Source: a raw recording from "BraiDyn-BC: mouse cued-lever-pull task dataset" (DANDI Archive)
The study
A shared dataset of wide-field cortical calcium imaging with behavioural measurements. Water-restricted, head-fixed mice learned over 15 sessions to pull a lever with the right forelimb after a tone for water; they were also imaged at rest and, under anaesthesia, during sensory stimulation. The collection was made to relate cortex-wide activity to movement and learning.

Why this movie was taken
It is one of many resting-state recordings, not chosen for its content. Male mouse VG1-GC#85 (VGluT1-Cre::Ai162, 127 days old) was awake and satiated after the day 15 task; no tones or rewards, lever free to pull. GCaMP6s in excitatory neurons reports population calcium, not single cells, through the intact skull. Left panel: blue-excited fluorescence, fixed contrast. Right panel: blue minus violet dF/F (brighter = more active; some blood-flow signal may remain on vessels), relative to each pixel's 25th percentile in the clip, -7.4% (black) to +33.0% (white). Olfactory bulbs at top, visual cortex at bottom, left hemisphere on the left. 199 frames, 0-59.4 s, about 0.3 s apart, each averaging 9 raw frames, so faster changes are blurred. Scale not recorded. Lever pulls: 6.8, several between 21.1 and 27.3, and 35.8 s; no licks. Load-sensor body movement was above session average in the 2 s bins from 6, 20-26, 36, 42 and 54-58 s.

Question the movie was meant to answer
How does activity across the dorsal cortex vary over time and place in an awake resting mouse, and does it relate to spontaneous movements and lever pulls?

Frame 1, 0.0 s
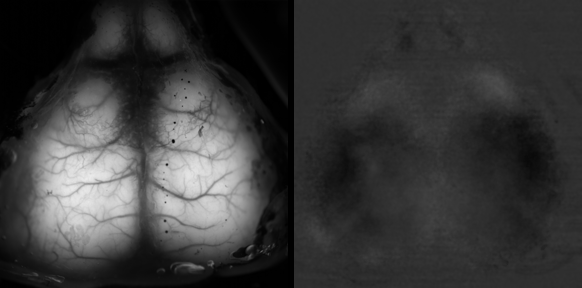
The dorsal cortex of an awake, head-fixed mouse is viewed through intact skull: olfactory bulbs in front, then frontal and motor cortex, somatosensory cortex more laterally, and retrosplenial and visual cortex behind. VGluT1-positive excitatory neurons carry GCaMP6s. When they fire, calcium enters and the indicator brightens, so each patch sums many cell bodies, dendrites and axons. GCaMP6s decays over roughly a second, so brief bursts appear prolonged. Haemoglobin absorbs light, which makes the branching surface vessels and midline sinus dark; the violet correction should remove most blood-flow change.

These areas are coupled by thalamic input, long-range corticocortical axons and the corpus callosum, so the hemispheres often act together. In other awake mice, movement and arousal drive much of cortex at once. This recording asks whether that holds during rest, when no tone or reward prompts a pull.

The cortex now is in a low-activity state. Most of it sits near its baseline, and the lateral, probably somatosensory, territories of both hemispheres fall below it, in a roughly mirror-image pattern. Only anterolateral frontal cortex is slightly raised, more on the right. That could be weak local activity or the tail of an earlier event; one frame cannot decide. No lever pull is logged yet.

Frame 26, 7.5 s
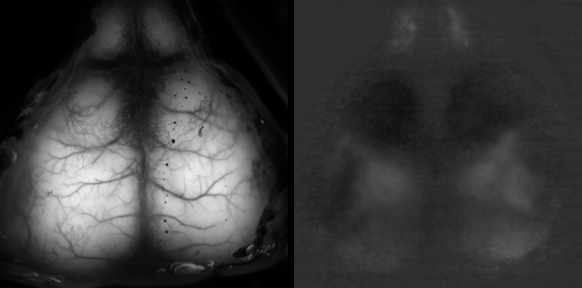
Excitatory populations pass through several bilateral phases and then reverse their front-to-back pattern around the lever pull at 6.8 s. The weak frontal signal at 0.0 s is gone by 0.3 s; anterolateral frontal cortex, probably including orofacial motor areas, then flares to about 13% by 0.9 s, collapses by 1.5 s and rebuilds from 2.1 s into a broad rise that peaks near 3.3 s. At 5.1 s activity concentrates in frontal and lateral, probably somatosensory, cortex while a more medial parietal patch falls.

Nearly all dorsal cortex rises in the sample that contains the pull (6.6-6.9 s), and the midline sinus brightens with it, so part of that rise may be vascular or motion-related. Parietal cortex takes over at about 12% at 6.9-7.2 s and is already fading by 7.5 s, when frontal cortex has dropped below baseline. Motor commands and limb feedback could drive this, but a right-limb signal alone should favour the left hemisphere, so posture or arousal is probably involved. The frontal activity came too early for pull feedback; in other mice, motor and limb cortex change seconds before self-initiated pulls (PMC9671502). The dips could reflect reduced firing or residual blood flow. The olfactory bulbs brighten around the pull, perhaps with sniffing, which was not measured.

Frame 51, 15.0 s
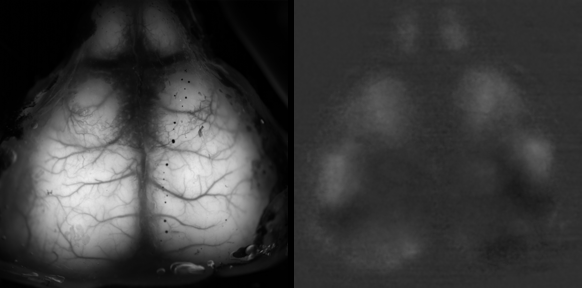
Excitatory networks keep cycling through mirror-image patterns after the pull, with no further pull logged and no above-average body movement after the 6-8 s bin. Overt movement is therefore not needed for large activity. Frontal and lateral sensorimotor cortex sink together to a trough near 8.4 s, and by 8.7 s medial frontal cortex has escaped it. Anterolateral frontal and lateral cortex then rebound abruptly at 9.3 s, and frontal activity stays high until 12.0 s, reaching about 19% at 11.4 s, when posterior cortex falls below baseline. It drops from 17% to near zero by 12.6 s. That is quicker than the usual GCaMP6s half-decay of about 0.4-0.7 s in transgenic mice (PMC4177405), so firing must have stopped and some other signal, perhaps vascular, may add to the fall.

By 13.8 s medial frontal cortex and lateral, probably whisker-related somatosensory, cortex are active together. At 15.0 s the lateral patches persist as frontal activity shifts laterally again. Callosal and shared thalamic input probably keep the hemispheres matched, though a posterior patch at 12.6 s is mainly right-sided. Whisking or facial movement, which the load sensor could miss, might contribute. The dips are broad rather than vessel-shaped, but delayed blood-volume change in tissue remains possible.

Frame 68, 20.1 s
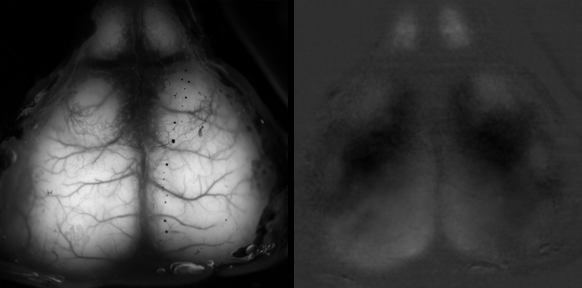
Excitatory networks repeat the front-to-back reversal seen around the first pull, this time before any new pull is logged, so the 6.8 s pull need not have caused it. The lateral patches fade by 15.9 s as posterior cortex falls. Anterolateral frontal activity waxes and wanes, then by 17.4 s extends bilaterally into lateral, probably orofacial and whisker-related, sensorimotor cortex and peaks near 18.0 s.

At 18.3 s the rise briefly includes midline and posterior areas, as might follow a shared arousal or thalamic input. It narrows again to the frontal and lateral territories by 19.2 s. These collapse by 19.8 s, and at 20.1 s a more medial sensorimotor strip is well below baseline in both hemispheres while retrosplenial and visual cortex are raised.

The collapse comes just before the 20-28 s run of above-average movement bins, so it may accompany movement onset or postural preparation. Decay of GCaMP6s alone cannot take the strip below baseline; reduced firing or undercorrected blood-volume change could. The olfactory bulbs stay slightly raised throughout, without a clear change at the switch.

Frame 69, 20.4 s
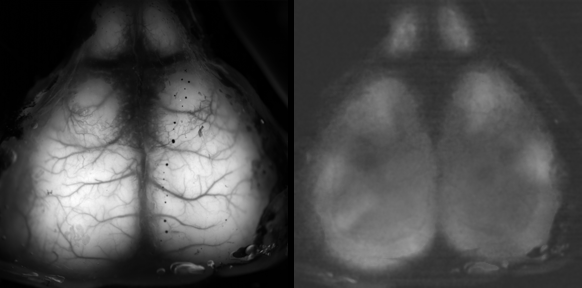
Excitatory populations switch on across almost the whole dorsal cortex within one 0.3 s sample, replacing the front-to-back reversal with shared activation. Frontal, lateral and posterior cortex all rise in both hemispheres, and the suppressed sensorimotor strip recovers, leaving only a weaker patch, clearest on the left. Such a fast rise suits calcium entry during near-synchronous firing and is too quick for most blood-volume change. The strip's recovery does not settle what caused its dip, since new firing could mask a lingering vascular signal.

The rise falls in the first above-average movement bin and about 0.7 s before the next pull, at 21.1 s, so pull feedback cannot explain it. Movement onset with an arousal surge is likely, as in other awake mice, perhaps through neuromodulatory and thalamic input. Local drive is still uneven: a lateral, probably somatosensory, patch is strongest on the right, and an oblique posterolateral band on the left. The olfactory bulbs brighten further, compatible with sniffing.

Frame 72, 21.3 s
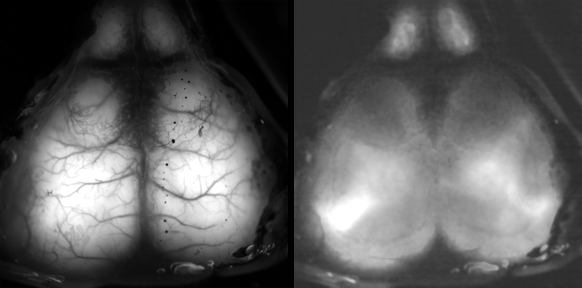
Excitatory activity moves out of frontal cortex and builds in parietal and posterolateral cortex of both hemispheres around the 21.1 s pull. By 20.7 s the anterolateral frontal patches are fading while broad central patches, probably limb and trunk somatosensory cortex, rise just behind the suppressed strip. These grow to about 24-28% by 21.3 s, as does the oblique posterolateral band, perhaps posterior whisker or neighbouring association cortex, which reaches the display ceiling on the left from 21.0 s. Frontal cortex sinks further, except for a strip beside the midline. Tissue just outside the posterior cortex brightens too, so some of the spread is probably scattered light; fluorescence from deep cortex can spread over 3-4 mm (PMC7647397).

The rise starts before the logged pull, so feedback from the completed pull cannot begin it, though limb or body movement leading into it could. Pull feedback may add to the last frame. A weaker version of this pattern appeared at 6.9-7.2 s, just after the first pull, suggesting a shared movement-related state. The left bias fits right-forelimb use only partly, because the right parietal patch is also strong and the left focus lies posterolaterally.

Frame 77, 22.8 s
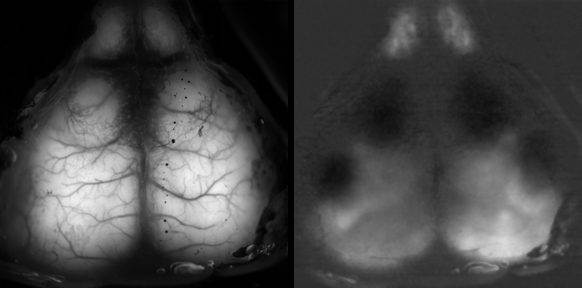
Excitatory activity in parietal and posterolateral cortex peaks and then ebbs as load-sensor movement drops from 4.4 times the session average at 20-22 s to 1.4 at 22-24 s, so the signal broadly follows how strongly the mouse moves. The lever is logged as pulled from 22.1 to 23.5 s while this activity drains, so holding it is not enough to sustain it. The left band shrinks from 21.9 s and the right parietal patch from 22.2 s. The fall is somewhat faster than average GCaMP6s decay and shared with the olfactory bulbs, so imperfect correction may add to lost firing.

Meanwhile four pockets sink below baseline: lateral, probably orofacial or whisker-related, cortex starts to fall from about 21.6 s, earlier on the left, and anterolateral frontal cortex is clearly below by 22.5 s. These territories were active together until 19.2 s, so they probably form a reciprocally connected sensorimotor network that quiets as a unit. Delayed, undercorrected blood-volume change after that activity could also contribute.

Hemispheric matching weakens by 22.8 s: right posterior, probably visual, cortex stays bright while its left counterpart fades. Lateralised visual input or posture is possible, but neither was measured.

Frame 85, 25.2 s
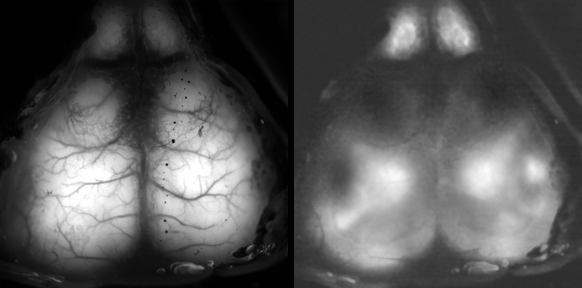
Excitatory populations in parietal cortex recruit again, more strongly, as movement rises from 1.4 to 4.0 times the session average and repeated pulls are logged (23.9, 24.3, 24.9-25.4 s). First the frontal and lateral pockets deepen sharply at 23.1 s, while the rest of cortex and the olfactory bulbs also dim, so a shared loss of drive is possible, though movement or imperfect correction could contribute. Frontal cortex is back near baseline by 23.7 s, too fast for blood volume alone, and the right visual signal fades.

Bilateral patches, probably limb and trunk somatosensory cortex, build gradually from 23.7 s, before the 23.9 s pull, and near the display ceiling by 25.2 s, joined by the left posterolateral band and the bulbs. The sensorimotor network does not recover as a unit: the right lateral pocket becomes a bright focus from 24.9 s while its left counterpart stays low. Left-sided whisker or facial input might explain this. The midline brightening at 24.9 s follows vessels, suggesting residual blood-flow signal.

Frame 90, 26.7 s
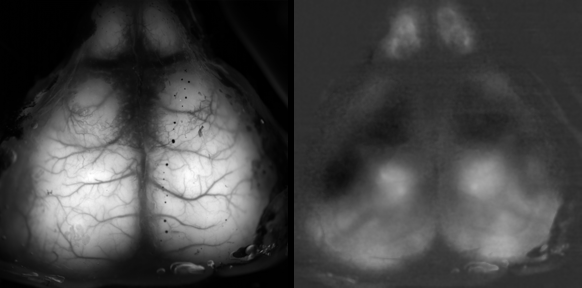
Excitatory activity in parietal cortex peaks and then drains away as load-sensor movement falls from 4.0 times the session average at 24-26 s to 1.2 at 26-28 s, which keeps movement-related drive or arousal as a likely source. The left patch, probably limb and trunk somatosensory cortex, peaks at 25.5 s and the right at 25.8 s, so the pair is coupled but not locked. The right lateral focus also peaks at 25.5 s and has nearly gone by 26.4 s, as a brief, one-sided sensory input might produce.

The loss steepens by 26.7 s, when posterior cortex and the olfactory bulbs dim too. That breadth and speed suggest a shared withdrawal of drive plus GCaMP6s decay, though blood-volume change or imperfect correction may contribute. It happens during a pull logged from 25.7 to 27.3 s, so operating the lever does not by itself maintain the parietal state.

The left lateral pocket meanwhile sinks further. At 26.7 s an anterolateral frontal rim rises in both hemispheres beside still-suppressed, more medial cortex. These frontal populations therefore do not always act as one unit. The rim may begin another frontal phase, but one frame cannot show that.

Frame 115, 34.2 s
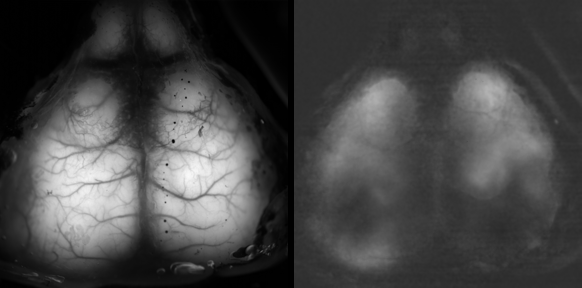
Excitatory networks leave the parietal-dominated movement state and return to frontal and lateral cycling, with no pull logged after 27.3 s and no above-average body movement after 28 s.

Just after the pull, at 27.9 s, suppressed frontal cortex has recovered within a broad rise, and the left parietal patch and posterolateral band outlast their right counterparts. By 29.1 s these have collapsed and both anterolateral frontal areas are active, so the 26.7 s rim probably did herald a frontal phase.

Nearly all dorsal cortex is raised at 30.3-30.6 s without detected movement, parietal cortex to about 15%, so shared drive, perhaps arousal or thalamic input, can arise at rest. Frontal cortex and paired lateral, probably whisker or orofacial, foci dominate at 31.8 s, then weaken. By 34.2 s frontal activity strengthens again, joined by right central sensorimotor cortex. The olfactory bulbs stay dim from 29.1 s, perhaps reflecting less sniffing.

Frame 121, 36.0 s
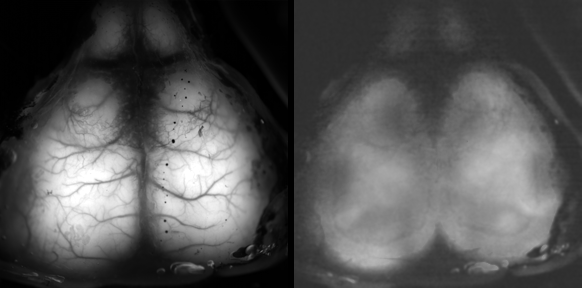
Excitatory populations move from a frontal phase into cortex-wide activation and parietal recruitment around the 35.8 s pull, much as they did near 21 s. The right central patch, perhaps limb sensorimotor cortex, fades by 34.8 s. Both anterolateral frontal areas then strengthen and extend laterally, while posterior cortex sinks, most deeply in the right posterolateral part at 35.1 s.

Nearly all dorsal cortex rises between 35.4 and 35.7 s, suggesting shared arousal or thalamic drive. The 0.3 s averaging leaves its order relative to the pull uncertain. By 36.0 s, as the movement bin starts, parietal patches and posterolateral bands stand out, and the olfactory bulbs brighten. The widespread rise at 30.6 s, without detected movement, gave way to frontal and lateral activity instead, so parietal recruitment may be the more movement-linked step, carrying limb or postural feedback. It is stronger on the right, whereas the posterolateral focus near 21 s favoured the left; right-forelimb signals alone explain this poorly.

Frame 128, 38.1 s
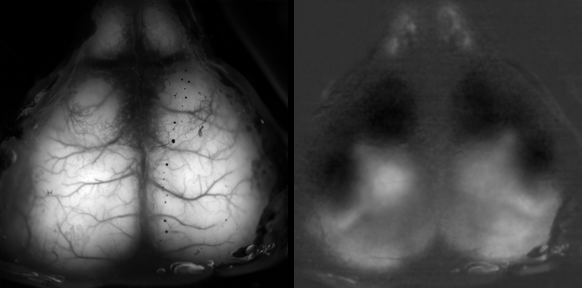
Excitatory activity narrows from the cortex-wide rise into a parietal and posterior pattern that lasts through the 36-38 s movement bin, strengthening its link to movement feedback or arousal. Frontal cortex falls to near baseline by 36.6 s, while the left parietal population, probably limb or trunk somatosensory cortex, becomes a compact focus and stays bright to 38.1 s. Such persistence needs continuing or repeated firing beyond GCaMP6s decay. The right-sided bias at 36.0 s was brief; the later left focus better fits right-limb feedback, though both hemispheres remain engaged.

Lateral cortex dips at 37.2 s, partly recovers at 37.5 s, then sinks deeply with frontal cortex by 38.1 s. Delayed blood volume after the broad rise may contribute, but the brief recovery is too fast for that alone. The olfactory bulbs brighten in patches, perhaps from glomerular input or mitral and tufted cells during sniffing, then dim as the frontal dip deepens.

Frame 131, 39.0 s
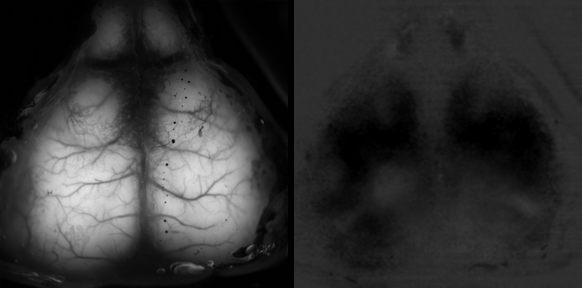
Excitatory networks lose the parietal and posterior state just as the 36-38 s movement bin ends, as expected if movement feedback or arousal had sustained it. Posterior and right parietal cortex fade fastest, reaching or falling slightly below baseline by 39.0 s. The left parietal population, probably limb or trunk somatosensory cortex, keeps a faint focus relative to its surroundings, consistent with its stronger drive and lingering GCaMP6s signal.

Both anterolateral frontal areas and a left lateral, perhaps whisker or orofacial, focus rise briefly at 38.7 s. By 39.0 s central, medial frontal and lateral sensorimotor cortex is deeply below baseline in both hemispheres, and anterolateral frontal cortex less so. The rise may be a short burst within a continuing trough. However, its loss within 0.3 s is faster than GCaMP6s decay should allow, so movement or imperfect correction may contribute.

The olfactory bulbs are back near baseline by 38.4 s, with only small spots still raised, and drop below it from 38.7 s, together with the posterior cortex they had brightened with.

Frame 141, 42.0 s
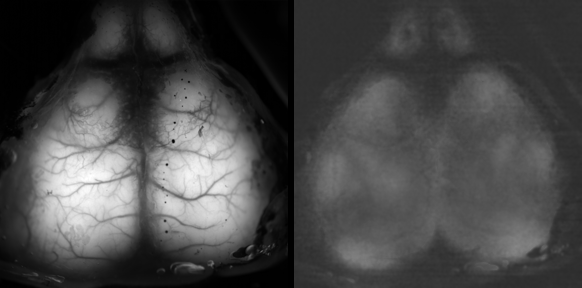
Excitatory networks pass through a movement-free sequence from frontal to visual cortex, then switch on almost everywhere as the 42 s movement bin begins. Both anterolateral frontal areas are active at 39.6 s, with retrosplenial cortex weakly raised, so the 38.7 s rise may have been a first burst of this phase. They fade by 40.5 s, while paired posterior, probably visual, areas strengthen, more on the right. Visual input or internally generated activity could drive these.

By 41.4 s a left lateral, perhaps whisker-related, focus and small medial frontal foci, clearest on the left, flank deep bilateral sensorimotor troughs. Reduced firing or delayed blood volume could produce the troughs.

By 42.0 s frontal, lateral and parietal cortex are raised and the olfactory bulbs brighten, as at 20.4 s. With no pull logged here, shared arousal or thalamic drive linked to body movement, perhaps with sniffing, explains this better than lever pulling.

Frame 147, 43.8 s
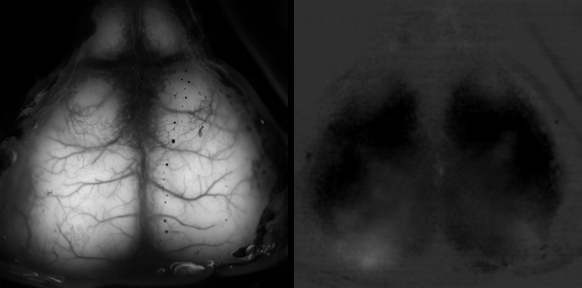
Excitatory networks repeat the sequence from cortex-wide rise to parietal recruitment to frontal-lateral trough, here without a lever pull. Pulling is therefore not required, and limb or postural feedback, or arousal, during the 42-44 s movement bin is likelier. Frontal activity fades from 42.3 s while paired parietal patches, probably limb and trunk somatosensory cortex, and posterolateral bands strengthen to a peak near 42.6 s. The peak is bilateral but stronger on the left, about 15% against 10%, and roughly half that reached at 25 s, in step with the weaker movement in this bin.

As parietal activity falls at 43.2 s, both anterolateral frontal areas rise briefly, then are lost by 43.8 s as frontal and lateral sensorimotor cortex sinks far below baseline. The 38.7-39.0 s sequence was similar, so a brief frontal burst within a growing trough may be a recurring step. The olfactory bulbs drop abruptly at 43.5 s; so broad and fast a fall suggests lost drive plus movement or imperfect correction. Left posterior, probably visual, cortex alone stays clearly raised.

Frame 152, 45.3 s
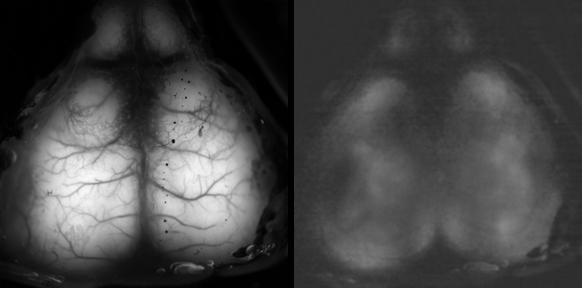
Excitatory networks climb from the deep trough to a broadly active state as the movement bin ends, with no pull logged and no above-average body movement after 44 s. Both anterolateral frontal areas lead, rising weakly at 44.1 s and strongly by 44.4 s. Lateral cortex recovers only briefly at 44.4 s, while central sensorimotor cortex lags, especially on the right, and fills in by 44.7 s. Retrosplenial and posterior cortex follow at 45.0 s. This order suggests frontal output recruiting other areas through corticocortical or thalamic loops, though a shared input with regional delays would look similar.

By 45.3 s frontal activity has weakened, and left parietal, right lateral to parietal and both posterior, probably visual, areas are moderately raised. Parietal cortex reaches only 7-8%, below the 12% or more seen in every earlier above-average movement bin, so it can be weakly recruited at rest without breaking its link to movement; arousal or small undetected movements could suffice. The olfactory bulbs, below baseline from 44.1 s, brighten only with this last step, perhaps as sniffing resumes.

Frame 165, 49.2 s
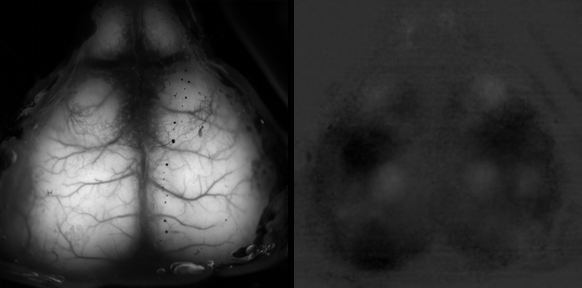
Excitatory networks cycle through frontal-lateral activity and into a sensorimotor trough with no logged pull or above-average body movement. At 45.9 s a left parietal focus, both anterolateral frontal areas and right posterior, probably visual, cortex are active while lateral cortex dips on both sides. By 46.5 s parietal drive has gone and frontal cortex dominates. A broad rise at 47.4 s spares the posterior midline, probably retrosplenial, cortex, then resolves by 48.0 s into strong frontal areas and paired lateral, perhaps whisker or orofacial, foci, as after 30.6 s. Undetected whisking or internally generated activity could drive this.

The olfactory bulbs fall to or below baseline by 45.9 s and stay low through the broad rise, so widespread cortical activation does not require bulb activity.

By 49.2 s central and lateral sensorimotor cortex and left visual cortex are below baseline, through reduced firing or delayed blood volume. Faint paired parietal foci remain, a weak version of the front-to-back reversal. Right visual cortex, active repeatedly until 48.6 s, also fades; its bias remains unexplained.

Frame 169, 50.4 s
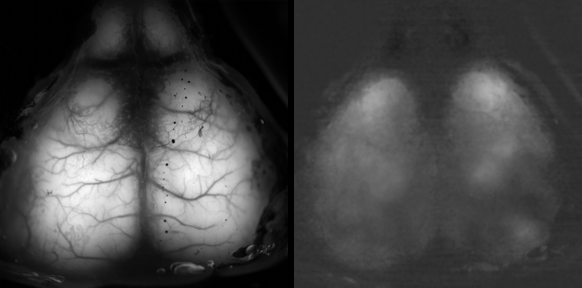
Frontal and lateral excitatory populations restart the cycle out of the 49.2 s trough, then activity spreads to central and parietal cortex, again without a logged pull or above-average body movement. Both anterolateral frontal areas and paired lateral, perhaps whisker or orofacial, foci switch on together by 49.5 s, while sensorimotor cortex between them stays suppressed. This selectivity favours a linked frontal-lateral network over uniform arousal. The lateral foci weaken by 49.8 s, quickly for GCaMP6s decay, so imperfect correction may add to a brief burst ending, whereas frontal firing probably continues.

By 50.1 s activity broadens, more evenly on the left, as right lateral cortex lags. By 50.4 s a compact right parietal patch and a more diffuse left one join persistent frontal activity. This resembles 44.1-45.3 s and fits frontal recruitment of other areas, or shared input with regional delays. Right posterior, probably visual, cortex is active again from 49.5 s, so its fade was brief. The olfactory bulbs stay near or below baseline.

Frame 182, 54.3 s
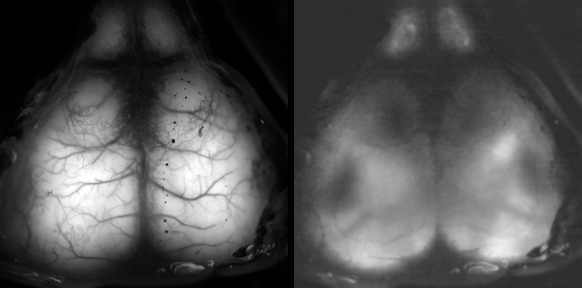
Excitatory networks leave the frontal-lateral state and reverse front to back around the start of the 54 s movement bin. Movement in the 52-54 s bin is already 0.8 of the session average, against 0.2-0.3 before it, so movement may have begun within that bin and preparation ahead of it cannot be shown. Frontal cortex and paired parietal foci are active at 51.0 s. By 51.6 s activity runs from frontal into lateral cortex while left visual cortex falls below baseline, and by 52.2 s most of the frontal drive has gone. At 52.8 s lateral frontal and central sensorimotor cortex dips, through reduced firing or delayed blood volume, and retrosplenial and visual cortex rise through 53.1 s.

From 53.4 s most cortex behind the frontal areas is raised. By 54.3 s left parietal, right sensorimotor and right visual populations are strong around paired lateral troughs. No pull is logged. The olfactory bulbs brighten at 52.8 s and more strongly at 53.4 s, together with posterior cortex, perhaps with sniffing. The transient along the midline sinus at 53.4-53.7 s is probably vascular or motion-related, so some of that rise may not be neuronal.

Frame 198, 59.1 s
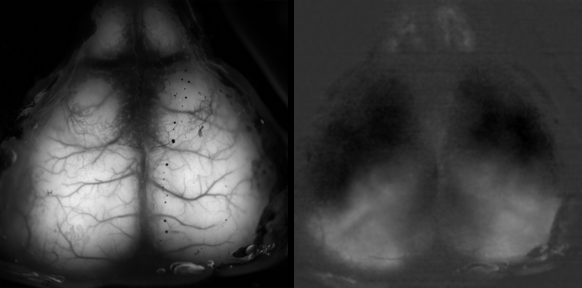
Excitatory populations in parietal and posterior cortex hold the movement state for nearly five seconds (53.7-58.5 s), the longest unbroken episode in the clip, through bins with about 2.9 times average body movement but no pull. Sustained limb or postural feedback, or arousal, is therefore likelier than lever use. Paired parietal patches, probably limb and trunk somatosensory cortex, stay at 18-22% to 58.2 s, which needs renewed firing. Visual cortex is strongest until 55.5 s, then weakens as the left posterolateral band builds, reaching the display ceiling at 57.0-58.2 s. This left focus without a pull weakens its link to pulling, though other right-sided limb or whisker input remains possible.

Frontal and lateral troughs deepen at 55.2 s; frontal cortex recovers by 57.6 s, while the right lateral trough outlasts the left at 56.7 s. By 59.1 s parietal activity has fallen to a few percent and frontal and lateral sensorimotor cortex is below baseline again, as movement in this bin drops to 1.5. Reduced firing or delayed blood volume could contribute; vessel-like midline brightening at 58.2 s suggests residual vascular signal. The olfactory bulbs fall to baseline from 56.4 s, while parietal activity continues, and return at 58.2 s, so they do not simply follow movement.

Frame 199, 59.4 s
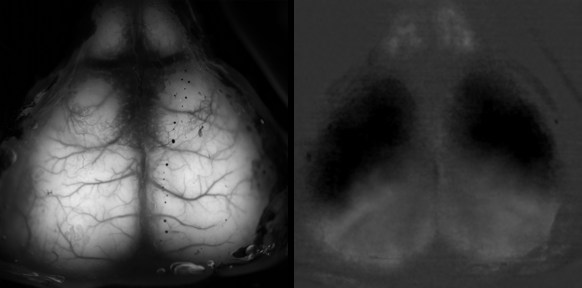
Excitatory networks end the clip completing their withdrawal from the parietal and posterior movement state, as load-sensor movement falls to 1.5 times average from 2.9. Parietal populations are back at baseline on both sides after a steady decline since 58.2 s, at a pace compatible with falling firing plus GCaMP6s decay, and lateral posterior cortex and the left posterolateral band are now faint. Retrosplenial cortex beside the midline holds or rises slightly, so posterior activity evens out rather than all shutting off.

Frontal and lateral sensorimotor troughs deepen to the display floor in both hemispheres, as after earlier parietal episodes; reduced firing or delayed blood volume remains unresolved. The olfactory bulbs change little, staying slightly above baseline.

Across this minute, cortex cycles between frontal-lateral and parietal-posterior states. The second follows movement closely, with parietal cortex averaging about 15% in above-average movement bins and 3% in the others, but neither pulls nor detected movement is required for large activity.

